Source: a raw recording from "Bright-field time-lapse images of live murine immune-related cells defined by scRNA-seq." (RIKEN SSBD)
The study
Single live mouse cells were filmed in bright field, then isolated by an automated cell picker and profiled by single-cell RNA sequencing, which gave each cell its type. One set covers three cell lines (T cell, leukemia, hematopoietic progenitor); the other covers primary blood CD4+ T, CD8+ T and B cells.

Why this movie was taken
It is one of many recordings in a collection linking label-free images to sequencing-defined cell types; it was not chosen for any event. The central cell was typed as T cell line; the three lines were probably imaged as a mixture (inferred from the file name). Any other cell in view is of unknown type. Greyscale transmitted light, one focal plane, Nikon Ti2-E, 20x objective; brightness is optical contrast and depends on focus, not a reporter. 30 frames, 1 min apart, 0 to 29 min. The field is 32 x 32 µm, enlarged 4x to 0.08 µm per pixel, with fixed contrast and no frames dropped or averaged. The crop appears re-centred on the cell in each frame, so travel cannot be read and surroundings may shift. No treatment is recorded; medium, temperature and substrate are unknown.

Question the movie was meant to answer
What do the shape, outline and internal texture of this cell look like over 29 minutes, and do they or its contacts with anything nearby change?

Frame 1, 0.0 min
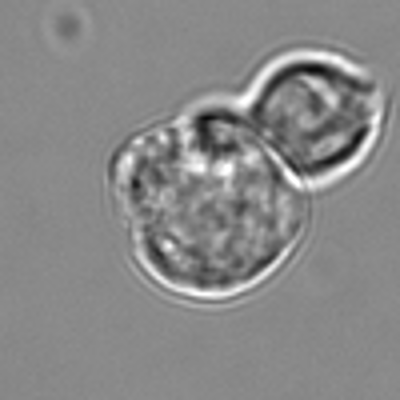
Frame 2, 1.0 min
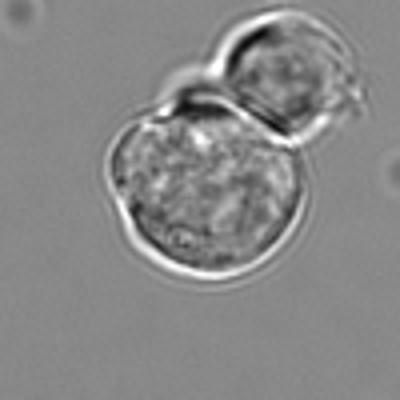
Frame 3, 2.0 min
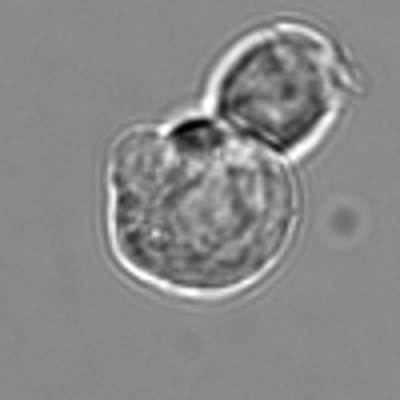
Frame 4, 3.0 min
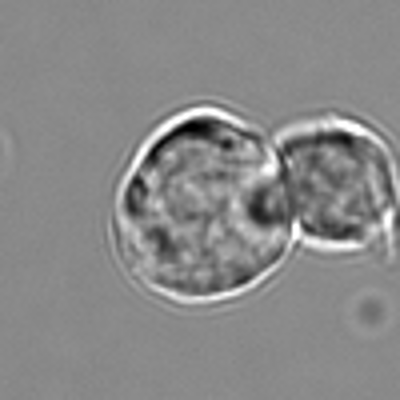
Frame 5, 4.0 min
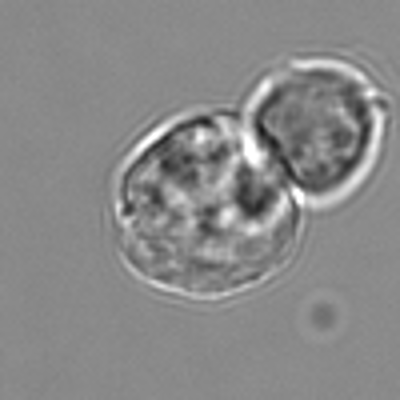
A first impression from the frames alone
The internal dark ring or U and the recurring lobe may be one persistent protrusion seen from two directions. The dark structure's form follows the T-line cell's rim contrast. In bright-rim frames it tends to appear at the margin as a dark cap, corner or lobe (0-2, 14, 20, 22-25, 29 min). In inverted-rim frames it tends to lie inside the outline as a ring, wedge or U about 3-4 µm wide (15, 16, 18, 21, 26-28 min). The ring is about as wide as the lobe, and ring changes to lobe within a minute at 21-22 and 28-29 min. One appendage seen end-on after a roll and side-on otherwise would unite the vacuole, fold and lobe readings, and would mean the lobe is not regrown each time. Other T cells keep a uropod for many minutes and can hold neighbours with it, but calling this a uropod is a guess. Intermediate frames (3-9 min) fit less cleanly.

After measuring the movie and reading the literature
A T cell's lobe or ring at contact
In one mouse T-line cell touching a crawling neighbour, from 12 to 29 minutes a dark body lay at the edge in all 7 bright-outline frames and inside in all 8 dark-outline frames, which could be one lasting protrusion seen from different angles, but that is untested, it does not hold clearly in the first 12 minutes, and its owner is unknown.

The tests that would settle this could not be run: there is no 3D image, membrane label, second pair or blind score. What follows is one pair of cells in one plane.

A round T-line cell touches a smaller, crawling neighbour for 29 minutes, and a dark body a few micrometres wide lies near the contact in essentially every frame. The first reader proposed that its lobe and ring forms are one protrusion seen from two directions.

The pattern behind that idea is real in the second half and unclear in the first. At 12-29 min the body is more than 5 µm from the cell centre in 7 of 7 bright-rim frames and nearer in 8 of 8 inverted-rim frames. At 0-11 min only 3 of 6 bright frames and the single inverted frame fit. The correlation is 0.63 overall, 0.82 late and 0.34 early. Six of the 15 late frames were placed by hand, and the cut was chosen afterwards; automatic picks alone give 0.49, and a cruder localiser gave only 0.18.

Focus drift is not a good full account. A debris dot looks unchanged over 0-11 min while the rim changes. A fainter one looks unchanged across 25-26 min, when the rim inverts and the body moves 3 µm inward. The neighbour's rim does not follow. Other late frames lack such a check.

So a single protrusion viewed from different angles is the best reading for 12-29 min, at about 50%. For the whole movie I give about 25%. The body moves from one side of the contact to the other between 11 and 12 min. A path measure also places it nearer the neighbour in 11 of 14 frames at 0-13 min, but nearer the T cell in 12 of 16 later ones. Two different structures would explain that as well.

Ownership is open. In 7 of 7 late lobe frames the lobe lies on the T-cell side of the bright contact line. Yet its path to the T-cell body is not as dark as in five known tails of a leukemia-line cell, and the measure overlaps with that between two separate cells. Stalks running in from the contact in some frames, and the neighbour's outward-pointing front, would suit the neighbour's tail.

None of five other movies could test repetition. The record has no paper. The nearest result opened, PMC2965768, shows T cells holding partners by a uropod for over 20 minutes; PMC3022012 shows that lymphoid uropods can come and go. What is left as new is a possible label-free example in one pair. Whether it is a uropod, and whether it persists, is not shown.

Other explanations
Figures overlap and do not sum to 100%.
1. Two or more different things (a lobe that regrows, and a fold, vacuole or organelle cluster): about 40%. For: weak early association, side change at 11-12 min, early/late split in the path measure, few closed rings. Against: position and rim change together at 12-29 min (rho 0.88 for frame-to-frame changes).
2. Neighbour-owned tail under, over or pressed into the T-line cell: about 25%. For: by eye the neighbour's ruffled end points away and stalk-like columns run from the contact at 5, 8, 16 and 26-27 min; darker path to the neighbour in 11 of 14 frames at 0-13 min; similar dark-tipped tails in 1 of 1 leukemia-line movies. Against: in 7 of 7 lobe frames at 14, 20, 22-25 and 29 min the lobe-to-neighbour barrier equals the T-body-to-neighbour barrier, so the lobe lies on the T-cell side of the bright contact line.
3. T-line cell's own uropod-like protrusion: about 35%. For: the same 7 of 7. Against: lobe-to-T-body barriers there were -7 to +4, outside the -11 to -38 found in 5 of 5 leukemia tails joined to their own body, so membrane continuity is not shown.
4. Stage or autofocus drift as the whole cause: about 10%. Against: debris checks and no following by the neighbour's rim; but 12-24 and 27-29 min have no usable debris.
5. Coupling of halo and fitted radius: about 5% as the whole cause (rho 0.59 after dividing by radius).

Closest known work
Nearest: PMC2965768 (opened, passages). Live human T cells keep a Gag-marked uropod for almost 30 min and hold target T cells through it for over 20 min; most new contacts are at the uropod. Same: a lasting rear protrusion at a T-cell contact. Differs: human cells, labelled Gag and PSGL-1, no account of ring and lobe views with rim contrast. Left as new: only a possible label-free example in which one structure looks internal or external by view, in one pair, unproven.
PMC3022012 (opened, passages): Ramos B cells alternate between round and polarized form with reversible uropods, captured by macrophages. Same: lymphoid tail at a contact. Differs: antibody-coated B cells and macrophages; it supports regrowth as a rival.
PMC9090490 (abstract only): T-cell 3D shape dynamics including the uropod; no partner mentioned.
PMC3619129, PMC3757496 (abstracts only): molecular make-up of T-cell uropods.

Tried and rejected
First localiser: often picked the rim; rho 0.18, p=0.34; late half 0.37, p=0.13.
Band-pass finder: missed the lobe at 14, 22, 23, 29 min; hand placement was needed for seven frames. Blob darkness is not specific: frames below -30 were 27 in the main movie, 19 in plate8_26, 21 in plate12_56, 3 in plate13_86 and 0 in two others.
Neighbour long-tip angle: about +/-130 degrees in nearly every frame, set by the segmented crescent; discarded, so neighbour direction is by eye only.
Darkness-path barrier: known tail-to-own-body values (-11 to -38, 5 of 5) overlap values between the two different cells in the main movie (-25 to +49), so it cannot decide ownership.
Block permutation gave 0 of 3000; not relied on because placement was not blind.
Late debris search: only 25 and 26 min gave a usable matching spot.
Could the data handling have made this? Frames were not projected, averaged or dropped. Recentring shifts the crop but cannot move a structure relative to its own cell. Enlargement 4x from 0.32 µm pixels limits ring detail. The depositors' crop cuts the T cell at 13-16 min, which weakens rim scores there (26-38 rays). A single plane does turn height into contrast, and that is the untested core of the claim.

